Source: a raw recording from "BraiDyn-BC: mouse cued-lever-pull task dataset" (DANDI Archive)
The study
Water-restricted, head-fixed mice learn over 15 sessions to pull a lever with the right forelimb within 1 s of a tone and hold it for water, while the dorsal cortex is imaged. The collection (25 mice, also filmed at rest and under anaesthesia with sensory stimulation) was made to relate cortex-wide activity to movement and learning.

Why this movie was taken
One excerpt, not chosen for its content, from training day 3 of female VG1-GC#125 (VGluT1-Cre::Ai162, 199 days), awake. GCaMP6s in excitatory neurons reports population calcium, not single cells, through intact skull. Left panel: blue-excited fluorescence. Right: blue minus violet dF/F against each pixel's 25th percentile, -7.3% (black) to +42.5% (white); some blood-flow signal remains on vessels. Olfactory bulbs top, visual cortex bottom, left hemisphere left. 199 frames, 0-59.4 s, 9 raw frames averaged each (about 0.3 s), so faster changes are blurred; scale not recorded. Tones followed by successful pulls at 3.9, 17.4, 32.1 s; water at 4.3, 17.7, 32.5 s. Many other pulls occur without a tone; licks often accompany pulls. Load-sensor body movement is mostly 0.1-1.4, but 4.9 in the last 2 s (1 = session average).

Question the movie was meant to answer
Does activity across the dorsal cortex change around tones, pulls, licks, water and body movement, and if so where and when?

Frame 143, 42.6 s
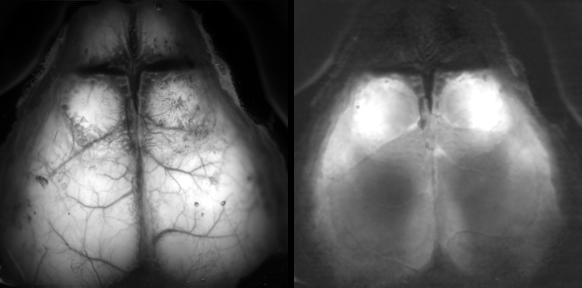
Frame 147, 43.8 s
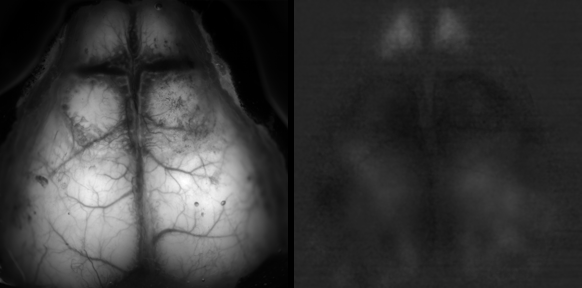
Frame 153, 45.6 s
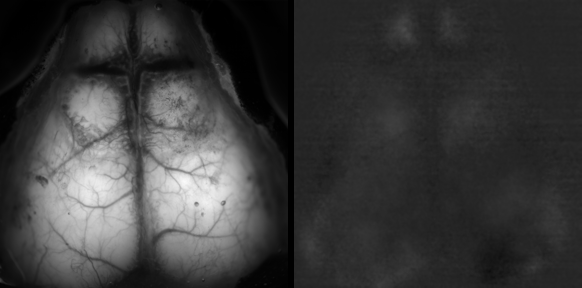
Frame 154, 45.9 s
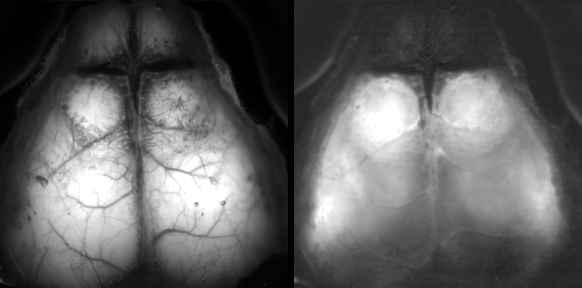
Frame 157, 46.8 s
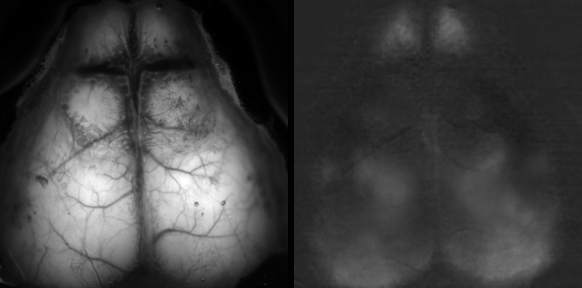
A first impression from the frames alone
Pull-linked bursts come in two complementary forms: retrosplenial-in with parietal-out, or parietal-in with retrosplenial-out. Frames: at 42.3-42.6 s retrosplenial cortex forms a bright wedge along the midline while the parietal patch site, especially the left, is a sharply dark disc inside the burst. At 45.9 and 52.5 s, also uncued pulls with licks, the parietal sites rise with frontal cortex and the posterior midline is the dark part. The same opposition appears between bursts: retrosplenial up and parietal down at 8.4, 25.2, 30.3 and 32.1 s; the reverse at 6.6, 20.1, 51.0 and 59.4 s. The notes treat the late patches as feedback that sometimes follows, and do not describe this switch. Established: rodent default-mode regions and lateral somatomotor networks often oppose each other in resting data. Inference: the network state just before the pull may decide which form the burst takes, so similar lever events could be internally started in one state and already posturally engaged in another.

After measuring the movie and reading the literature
Two burst forms are really one graded mix
Bursts of mouse brain activity around lever pulls differ in how strongly a midline area and a probable limb-touch area take part, but the mix is graded rather than two kinds, and mostly tilts toward the limb area after a pull (59 of 69 pulls, four mice).

The decisive tests, raw 30 Hz traces over all sessions with paw and pupil video, could not be run here. Those that could run go mostly against two burst types.

The reader saw something real. At 42.6 s the retrosplenial midline is bright and the paired discs relatively dark; at 45.9 and 52.5 s it is the reverse. Disc/midline values are 9.6/17.5, 24.8/10.7 and 20.4/4.3 %. The hemispheres agree and the blue channel alone shows the same contrast.

'Out' is only relative: both areas rise in 62 of 62 bursts, six movies. The midline rises more in 1 of 15 bursts in this clip. The share is continuous; two-cluster models lose in the clip and over all bursts, though they win slightly within mouse #125 and within #129. Overall the two areas go up together (r=0.70), and the negative correlation after global regression is ordinary in this clip.

State before the burst does not predict its form in the clip or in #125 pooled (rho 0.02, -0.05). In #129 it predicts peak balance (rho 0.76), but increments show the opposite sign (rho -0.48), so slow drift is as good an account.

What remains is a tendency. Disc-minus-midline rises across pull onset in 59 of 69 pulls, six movies, four mice. The 42.6 s burst itself reverses within 0.9 s. When the midline led at onset, the discs led within 1.2 s in 26 of 31 pulls; reversals at arbitrary midline-led times are also common (0.15 to 0.67 by movie), so part of this is chance. Midline-first is not a rule: it held at 31 of 69 onsets. After pull-linked bursts the discs dominate in 41 of 53, and without a pull in 9 of 28, but movies are mixed. Within #129 the change differs (p=0.006); within the clip it does not (p=0.59), and discs are sometimes high without any pull. Limb somatosensory feedback is therefore plausible but untested.

Averaging nine frames and slow GCaMP6s can merge successive events, and a one-minute excerpt can make one burst look like a class. Mouse #125 also has large events about a second or less wide, some without pulls, resembling aberrant events in some GCaMP6 lines (PMC5604087); frames here cannot decide.

The source paper describes area-specific pull-aligned time courses and probably plots the average (PMC12307678). PMC9671502 covers limb and retrosplenial activity before self-initiated pulls. Only the graded per-burst count is added here, in four mice.

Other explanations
1. Two discrete, state-selected burst types (about 7%).
For: one striking burst; two-component fits preferred in #125 pooled and #129; in #129 pre-pull P-S predicts P-S at the peak (rho 0.76, p 0.003).
Against: continuous index; 62 of 62 bursts raise both areas; pre-burst P-S does not predict the index in the clip (rho 0.02, p 0.93, n=15) or #125 pooled (rho -0.05, p 0.75, n=40); in #129 it does so with opposite sign (rho -0.48, p 0.037). Pre-pull against peak in the clip: rho 0.27, p 0.28. Slow drift of one signal could give the #129 link.

2. Ongoing opposition of medial-posterior and lateral somatomotor networks added to a common burst (about 18%; compatible with the main reading).
For: RSC seed maps show it after global regression in six movies; #129 has r=-0.65, which only 6% of tile pairs beat.
Against: regression forces negatives; #78 gives +0.27.

3. Interictal-like events in a GCaMP6 line (about 5% as full account; live for the bursts themselves).
For: #125 has brief (about 0.4-1 s), large events, some without pulls; #129 smaller ones; #78 and #119 none as sharp and large.
Against: most main-clip events coincide with pulls; 0.3 s bins cannot judge width; no electrophysiology.

4. Projection, averaging or excerpt (about 5%). Averaging 9 frames can merge successive events and, with slow GCaMP6s, exaggerate or hide an order. One 60 s excerpt can make a single RSC-in burst look like a class. Subtraction and display are unlikely: blue-only agrees and saturation is negligible.

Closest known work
Nearest: PMC12307678 (opened, passages): same data; area-specific pull-aligned time courses. What is left as new is only the per-burst count of a graded RSC/limb mix.

PMC9671502 (opened, passages): self-initiated lever pulls, widefield. Limb somatosensory cortex most informative of upcoming pulls; retrosplenial analysed; pulls biased to slow phases; variance usually falls; body-movement vectors form no clear clusters. Same: uncued pulls and areas. Differs: no RSC-against-limb burst comparison in passages read.

PMC5604087 (opened, passages): brief, large events in some GCaMP6 lines. Same: size, spread, brevity. Differs: genotype; pulls.

PMC10120783 (opened, passages): spontaneous against motorised locomotion; S1 most active in steady walk. Differs: no RSC/S1 switch seen.

PMC5328594 (opened, passages): spontaneous cortical motifs tied to neuron spikes; no pull bursts.

PMC13313688 (opened, passages): RSC first to show context discrimination in a whisker task; different question.

Work on cycling between medial and lateral cortical modules is a lead from memory; searches did not return it.

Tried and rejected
- Global regression as proof of opposition: rejected (34% of tile pairs more negative).
- Two clusters: lost in the clip and in all bursts, won slightly within #125 and #129.
- Pre-burst state as predictor: null in #125, mixed signs in #129.
- Pull against no-pull peak index: p=0.21 clip, 0.85 #125 pooled, 0.13 #129, 0.07 all.
- RSC-first as a general order: rejected, 31 of 69 pulls.
- Subtraction artefact: rejected by blue-only signal.
- First grouping of bursts by distance from pull onset replaced by distance from pull intervals.
- Last two literature searches were refused.

